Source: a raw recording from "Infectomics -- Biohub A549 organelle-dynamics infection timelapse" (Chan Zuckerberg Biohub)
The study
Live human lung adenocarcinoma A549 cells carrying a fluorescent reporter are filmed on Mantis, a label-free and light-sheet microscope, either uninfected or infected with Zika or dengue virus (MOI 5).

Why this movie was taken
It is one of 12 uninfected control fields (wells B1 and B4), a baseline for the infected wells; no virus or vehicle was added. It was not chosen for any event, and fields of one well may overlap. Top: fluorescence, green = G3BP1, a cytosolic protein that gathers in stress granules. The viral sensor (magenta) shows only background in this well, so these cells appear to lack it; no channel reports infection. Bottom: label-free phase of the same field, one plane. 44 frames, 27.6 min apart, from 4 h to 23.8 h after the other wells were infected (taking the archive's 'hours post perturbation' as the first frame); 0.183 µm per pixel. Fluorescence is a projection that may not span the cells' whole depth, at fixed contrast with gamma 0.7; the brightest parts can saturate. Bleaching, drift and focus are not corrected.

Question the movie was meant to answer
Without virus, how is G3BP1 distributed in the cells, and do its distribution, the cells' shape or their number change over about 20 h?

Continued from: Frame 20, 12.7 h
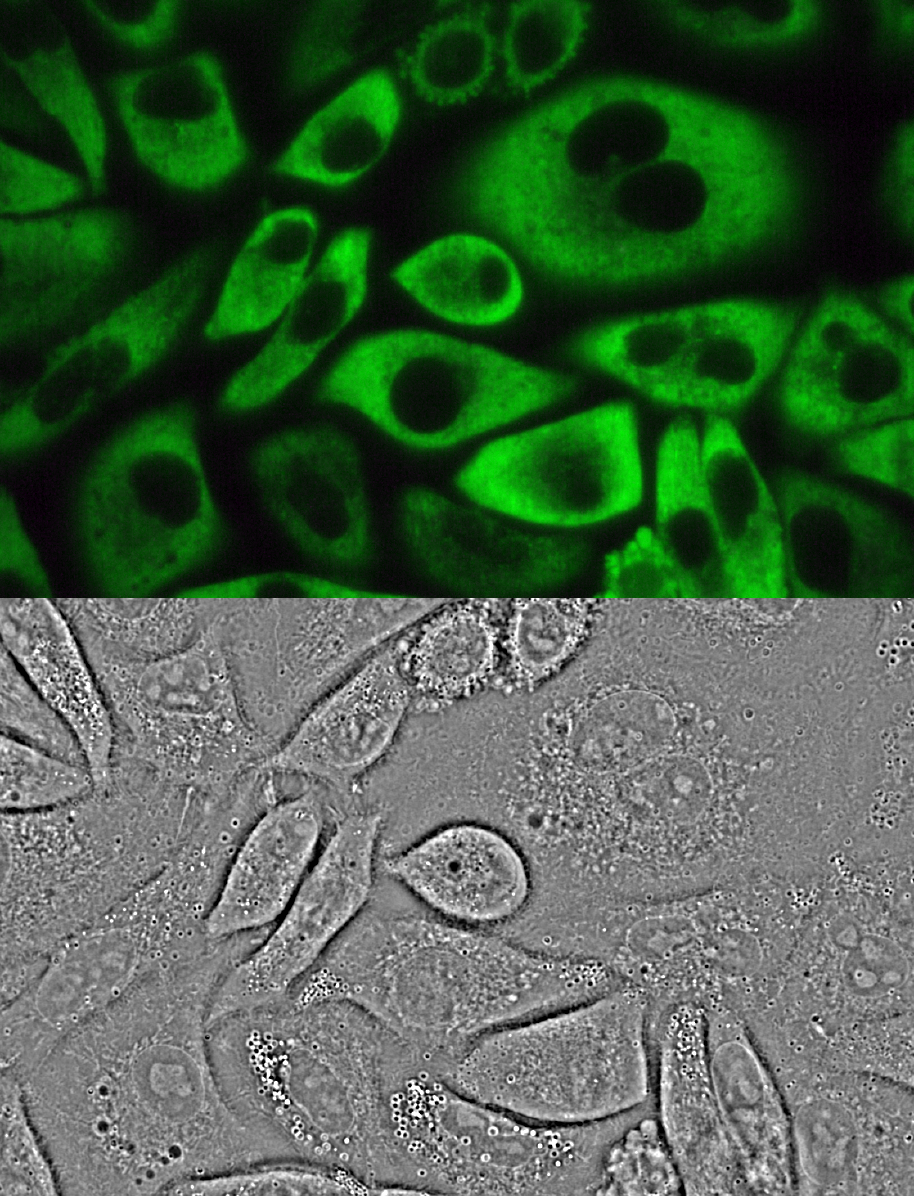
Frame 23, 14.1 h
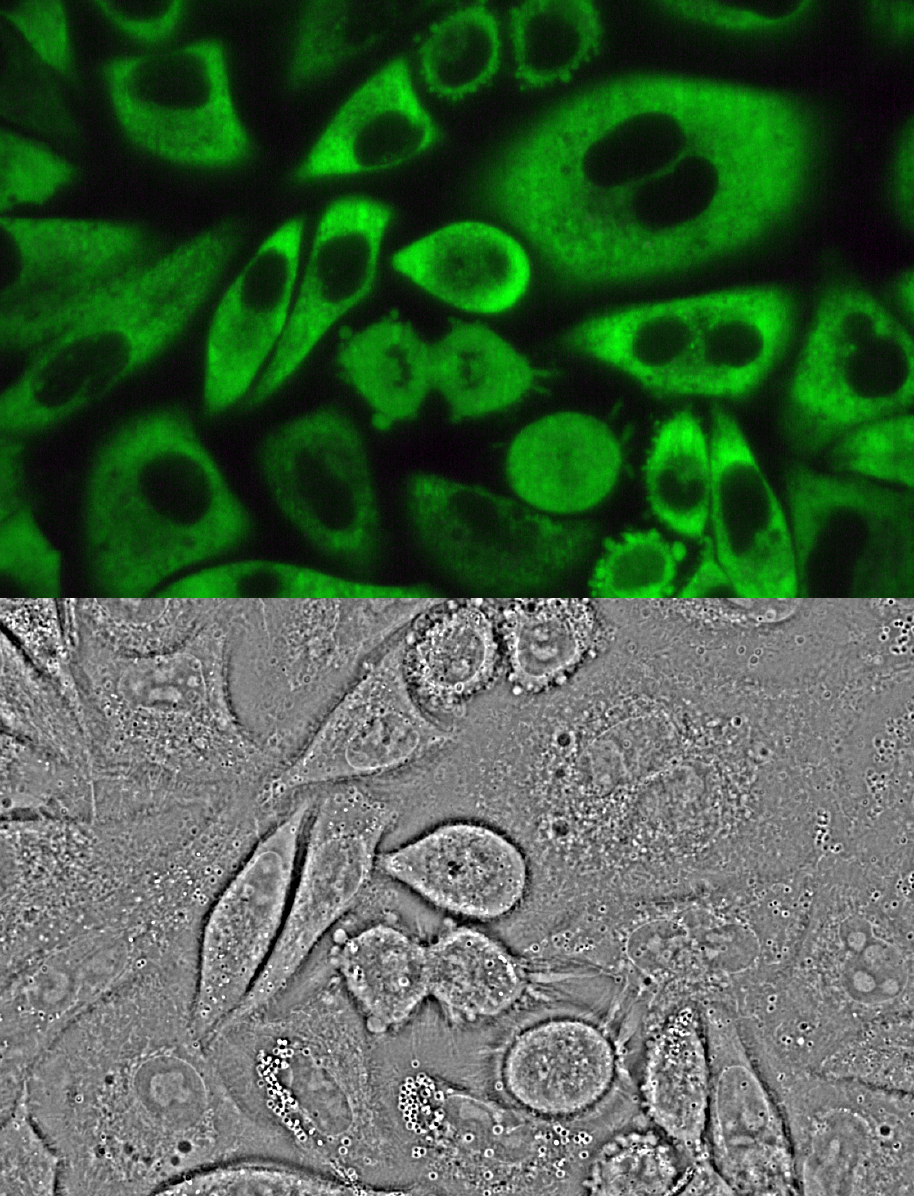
These unstressed cells enter a cluster of divisions, three neighbours at different stages. The large-nucleus cell below the teardrop-shaped one keeps a sharp nuclear void at 13.2 h. By 13.7 h G3BP1 fills that region while the body contracts to a lemon shape, as expected after nuclear envelope breakdown. By 14.1 h a deep furrow divides it, with a dark chromatin band in each half and blebs mainly at the outer poles, probably venting cortical pressure during cytokinesis. Its bright neighbour rounds only between 13.7 and 14.1 h, leaving retraction fibres. The slender cell to its side rounds by 13.2 h; a small daughter with a curved void appears by 13.7 h and re-spreads, still blebbing, by 14.1 h.

Mitotic cells look dimmer, probably because G3BP1 mixes into the former nuclear volume and the cells thicken; no granules form.

The teardrop-shaped cell's void blurs again, so its supposed interphase nucleus is less certain than I wrote. One older sister smooths at 13.2 h, then blebs again.

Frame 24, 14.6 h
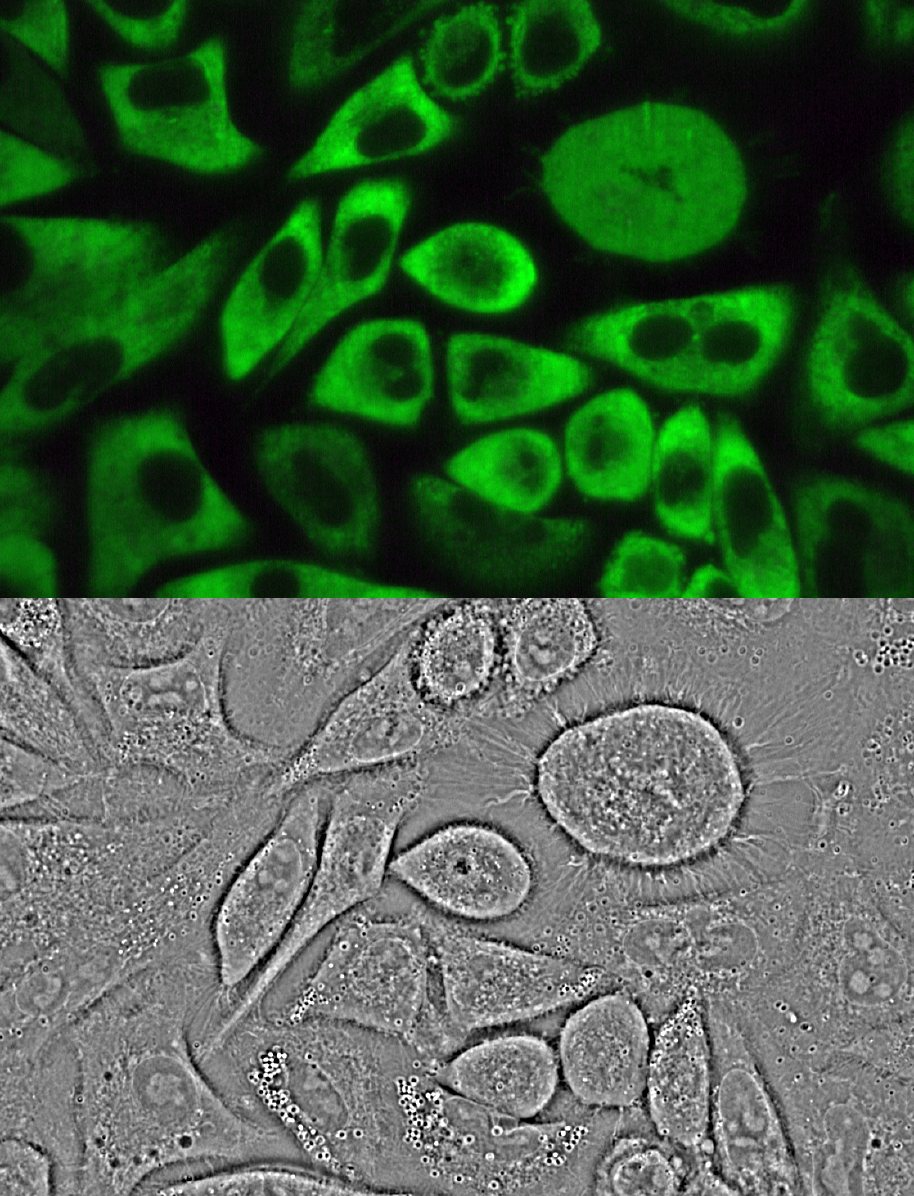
The binucleate giant enters mitosis, with both nuclei breaking down within the same half-hour, as expected when they share one cytoplasm and its mitotic kinases. Still spread with two sharp voids at 14.1 h, it has now contracted to a thick oval ringed by retraction fibres. G3BP1 fills both nuclear regions except for a thin, branched central band, probably chromosomes from both nuclei gathering together. The branching could reflect a multipolar spindle, since a binucleate cell often carries extra centrosomes, but an unfinished or tilted plate would look similar.

Below it, the furrowed cell becomes two smooth, spreading daughters with re-forming nuclear voids. Its round neighbour also divides, passing from a faint central band to two daughters with blurred voids. All four look brighter than their mother cells, supporting the idea that mitotic dimming comes from mixing and shape. The slender cell's daughter stops blebbing.

No G3BP1 granule fields form, even in the giant.

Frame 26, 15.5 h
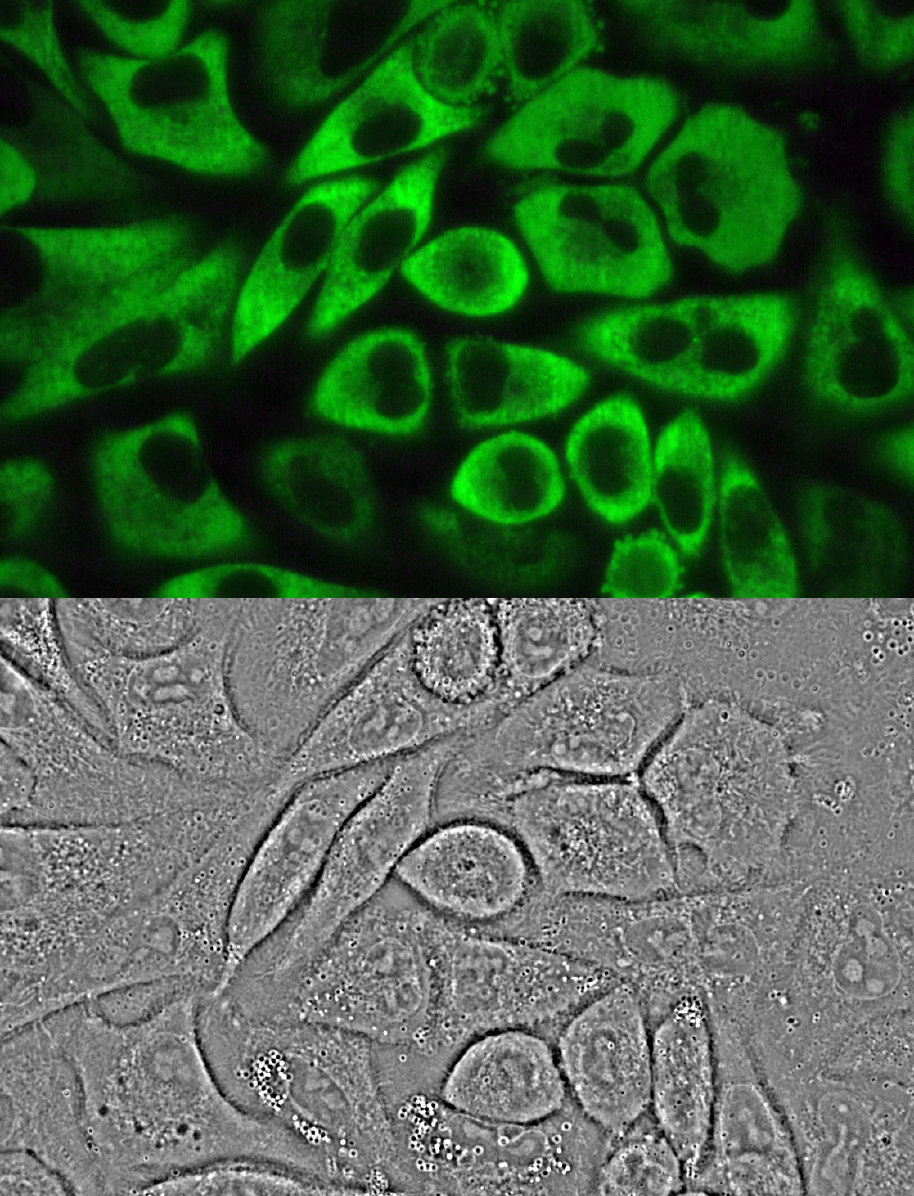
The binucleate giant divides three ways, which supports the multipolar-spindle reading of its branched chromosome band. At 15.1 h it is still one rounded cell, but the band has broken into scattered G3BP1-poor patches and the margin blebs, probably as chromosomes separate and the cortex contracts. By 15.5 h three broad daughters meet along a Y-shaped boundary, so furrowing and most re-spreading fit within half an hour, far faster than the older sisters, which still bleb. Each daughter has a lobed or paired G3BP1-free void rather than one smooth nucleus, probably because separated chromosome groups were enclosed together imperfectly. Three-way segregation usually leaves unequal chromosome sets, though ploidy is not visible here, and later re-fusion remains possible.

The four other recent daughters rebuild their nuclei: small, lobed or blurred voids become larger and rounder, as expected when chromatin decondenses and nuclear import resumes. G3BP1 stays diffuse, with no granule fields even after this abnormal division. The teardrop-shaped cell remains thick and unspread.

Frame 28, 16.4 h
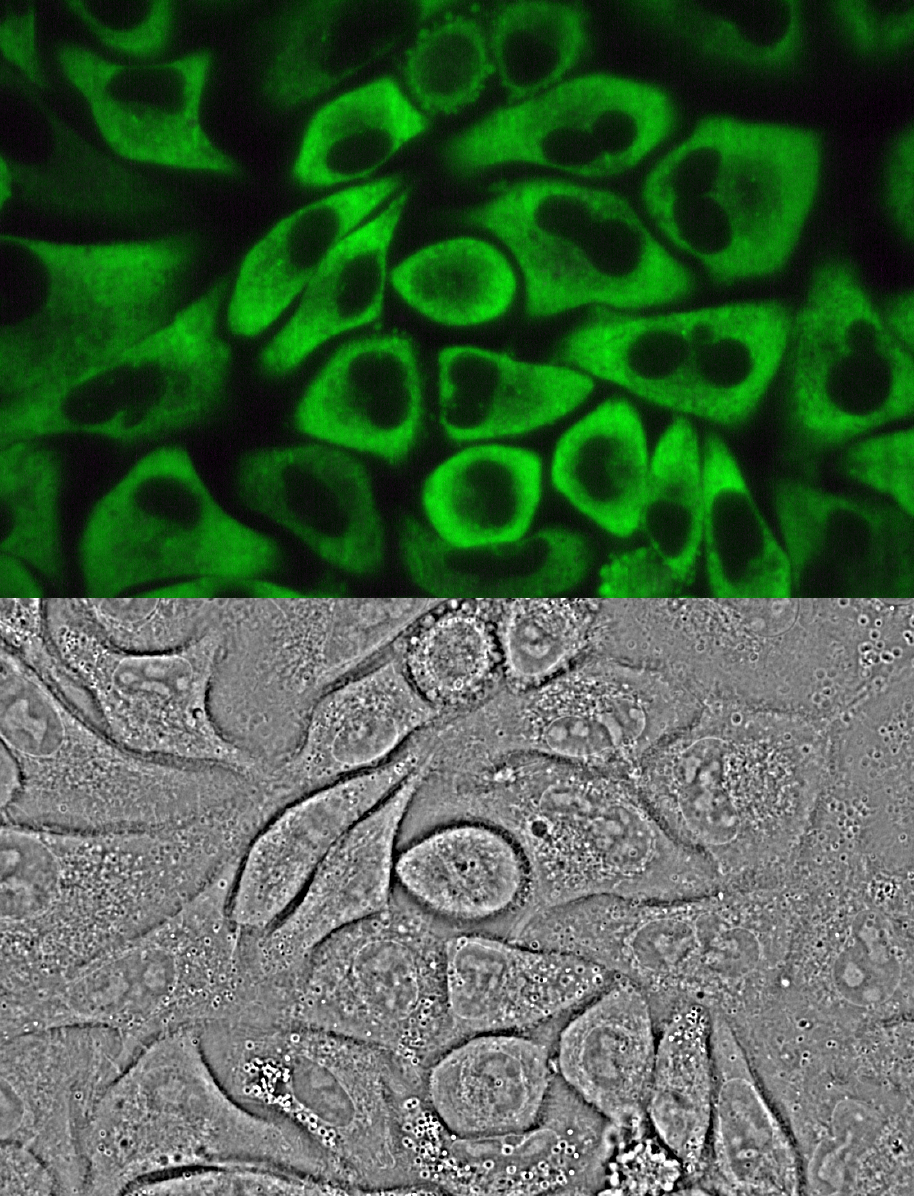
The giant's three daughters rebuild their nuclei and re-adhere, so the three-way division holds through the following hour. Their G3BP1-free voids enlarge steadily from 15.5 to 16.4 h, and nucleoli become clear in phase, as expected when chromatin decondenses, nuclear import resumes and rRNA transcription restarts. The nuclei stay lobed or paired, so growth has not erased the imperfect enclosure of chromosome groups. The thick junctions between daughters flatten, and the lower one draws out a long process. The bright, round daughter below also spreads into a polygon around a sharper, larger void.

Below the cluster, the cell that has blebbed since the first frame finally collapses by 16.0 h into a group of coarse blebs with dimmer, spread-out G3BP1. After some twelve hours of blebbing this probably marks a slow death, perhaps by apoptosis, though no death marker confirms it.

The paired spindle cells pull in their lower ends. One older sister smooths again while the other blebs. Small specks at the facing edges of two newborn cells are probably membrane protrusions; no granule fields form.

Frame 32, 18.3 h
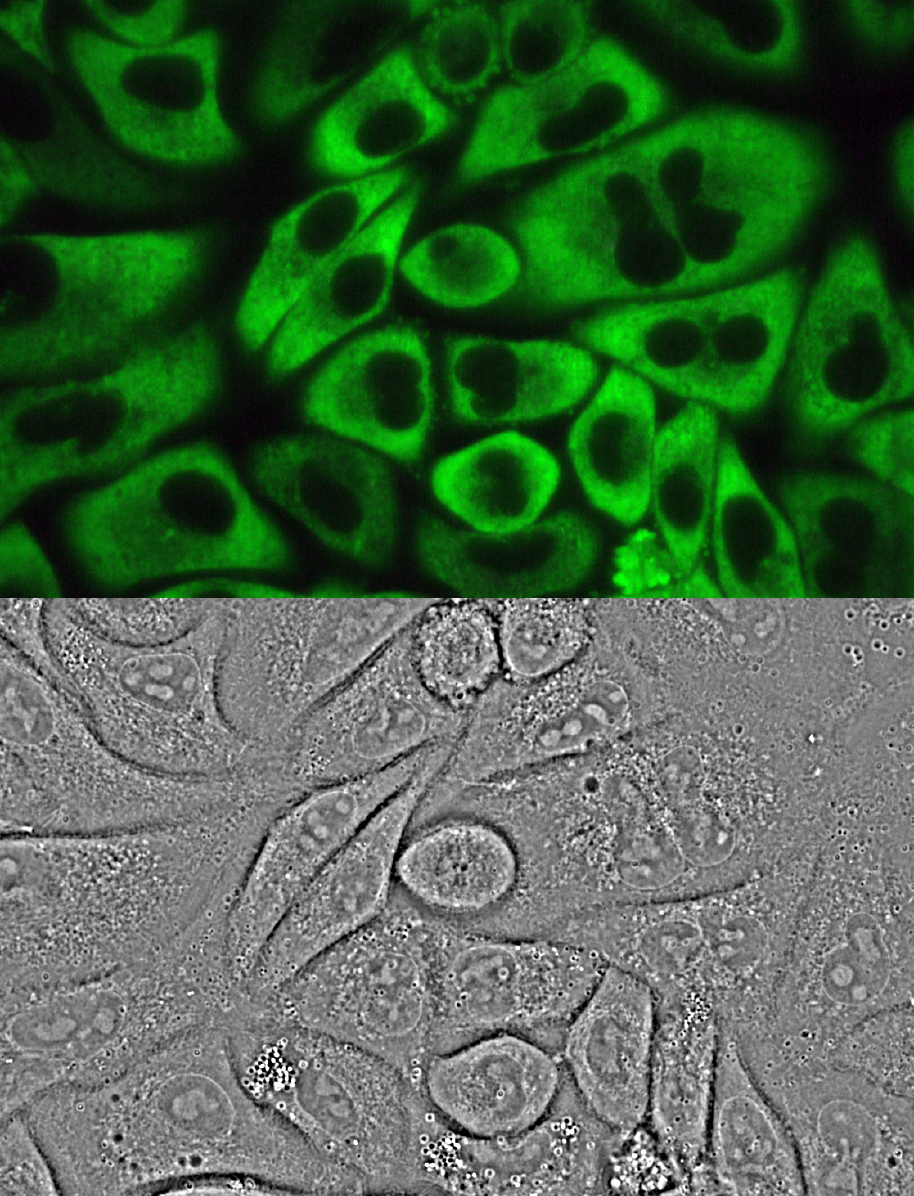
The giant's three-way division partly reverses, as two of its daughters merge back into one binucleate cell. At 16.4 h a G3BP1-free gap still separates most of their shared edge. By 16.9 h the border between the two lobed nuclei has opened into continuous cytoplasm, leaving only a short cleft at one margin, and by 17.4 h the cleft is gone too; the cell stays merged to 18.3 h. The sisters probably never completed abscission, so an intercellular bridge, perhaps kept open by trapped chromatin, widened as they flattened; in irradiated HeLa cells, bridged daughters have been reported to draw back into one binucleate cell (cited in PMC6721694). Fusion of fully separated cells is less likely but not excluded. The merged nuclei stay distinct and turn to lie side by side, perhaps through microtubule-based centring; the third daughter remains separate.

The bright, polygonal newborn rounds again by 17.4 h, then becomes angular by 18.3 h, so its adhesion is unsettled. The teardrop-shaped cell stays thick, and a small, sharp G3BP1-free compartment reappears, probably a vacuole. The coarsely blebbed remnant persists. No granule fields form, even after the merger.

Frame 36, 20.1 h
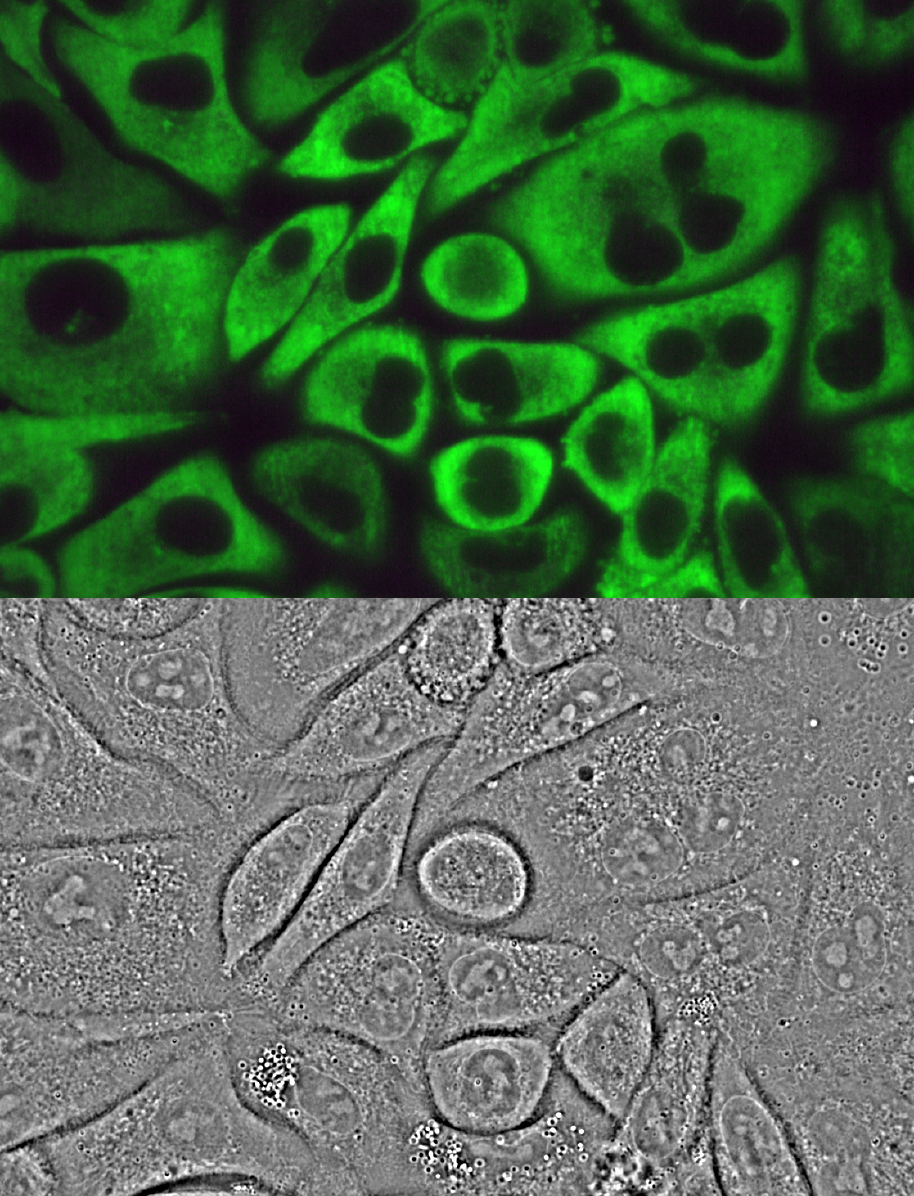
These unstressed cells trade substrate and re-set adhesion, while one cell at the field edge divides. That cell, cut by the lower-left edge, rounds by 19.2 h with G3BP1 dimmer and spread through its nuclear region, as expected after envelope breakdown. At 19.7 h a G3BP1-poor band crosses it, probably chromosomes, and by 20.1 h a smaller cell with a curved void lies there, which fits a daughter re-forming its nucleus; its sister is not clearly in view.

The large left-edge cell advances into the field, nucleus included, while the cell below it retreats, leaving its rear drawn into a thin tail by 19.7 h. This probably reflects protrusion in one and rear contraction in the other. Through the moving cell's nuclear void runs a small G3BP1-positive streak; a cytoplasm-filled fold of the envelope fits better than a stress granule.

The long-rounded cell sharpens its tip, then loses it between 19.7 and 20.1 h, so that adhesion failed after hours of weak attachment. Its small void disappears at the same step, perhaps because the cell turned.

In the merged giant, the upper lobe of one nucleus fades from 19.2 h, leaving three rounder voids, probably as it tips out of the sampled depth. One spindle cell withdraws its upper end, and the coarse-blebbed remnant becomes less distinct. No granule fields form.

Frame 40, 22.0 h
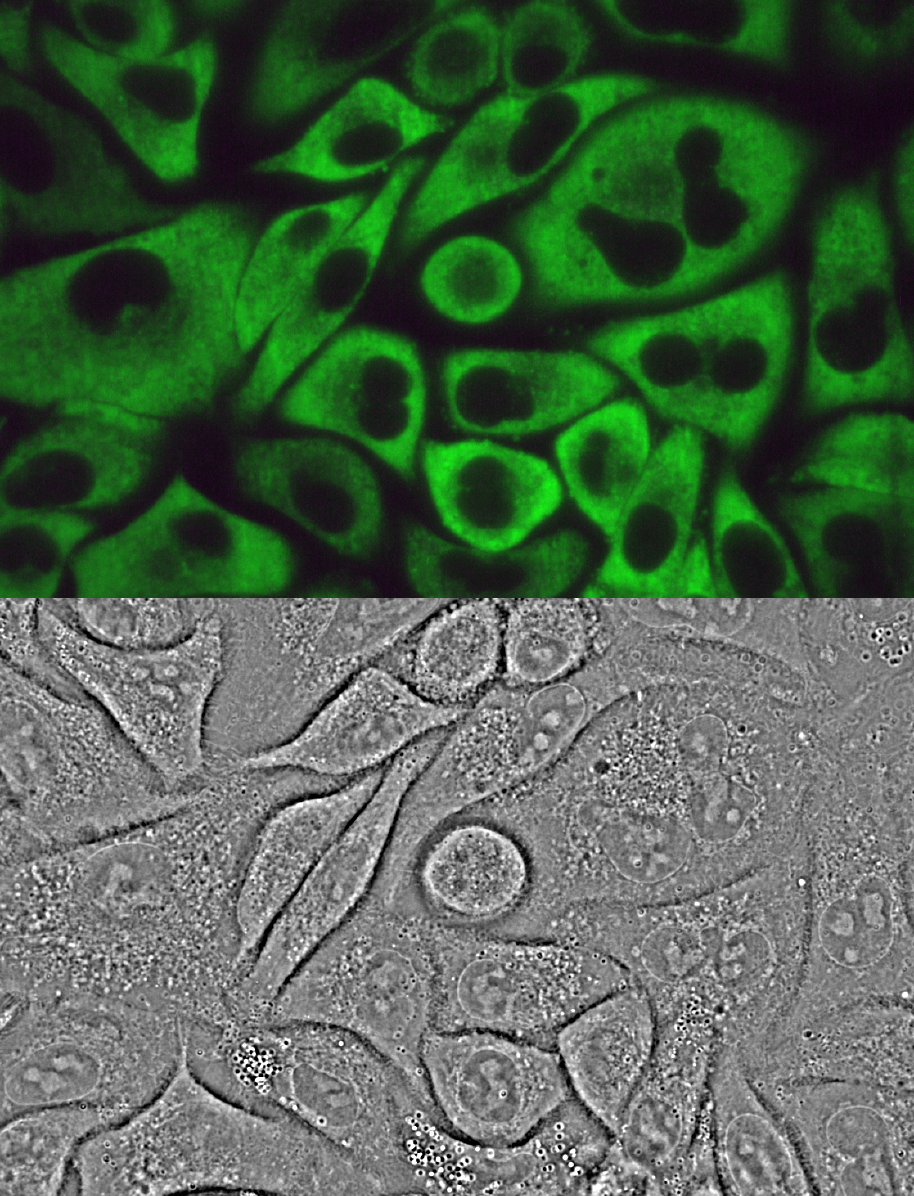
The merged giant rearranges its nuclei rather than dividing again, while a cell at the field edge probably divides. In the giant the upper two of the three rounded voids are broadly continuous from 20.6 h, and the third draws out a tapered arm by 21.5 h, where a lobe had faded from view. The cell therefore still holds two lobed nuclei, one from each re-merged daughter, their links passing in and out of the sampled depth. Vesicles cluster beside the nuclei, perhaps around a shared centrosome region. A small G3BP1-free spot matches a dark phase body that one daughter already carried before the merger, so it is probably a droplet or vacuole.

At the upper-left edge a spread cell contracts by 20.6 h, leaving a comb of retraction fibres as its G3BP1 dims and evens out. It blebs at 21.0 h and regains a nuclear void by 21.5 h, which fits mitosis, though only part of the cell is in view.

The left-edge cell carries its nucleus forward until its front meets the paired spindle cells. Its nuclear streak gives way to a notch open to cytoplasm, strengthening the envelope-fold reading. The cell below withdraws its thin tail by 20.6 h, and the upper-left triangular cell retracts and narrows.

The older sisters look smoother by 22.0 h, though earlier pauses reversed. The isolated cell stays round. No granule fields form.

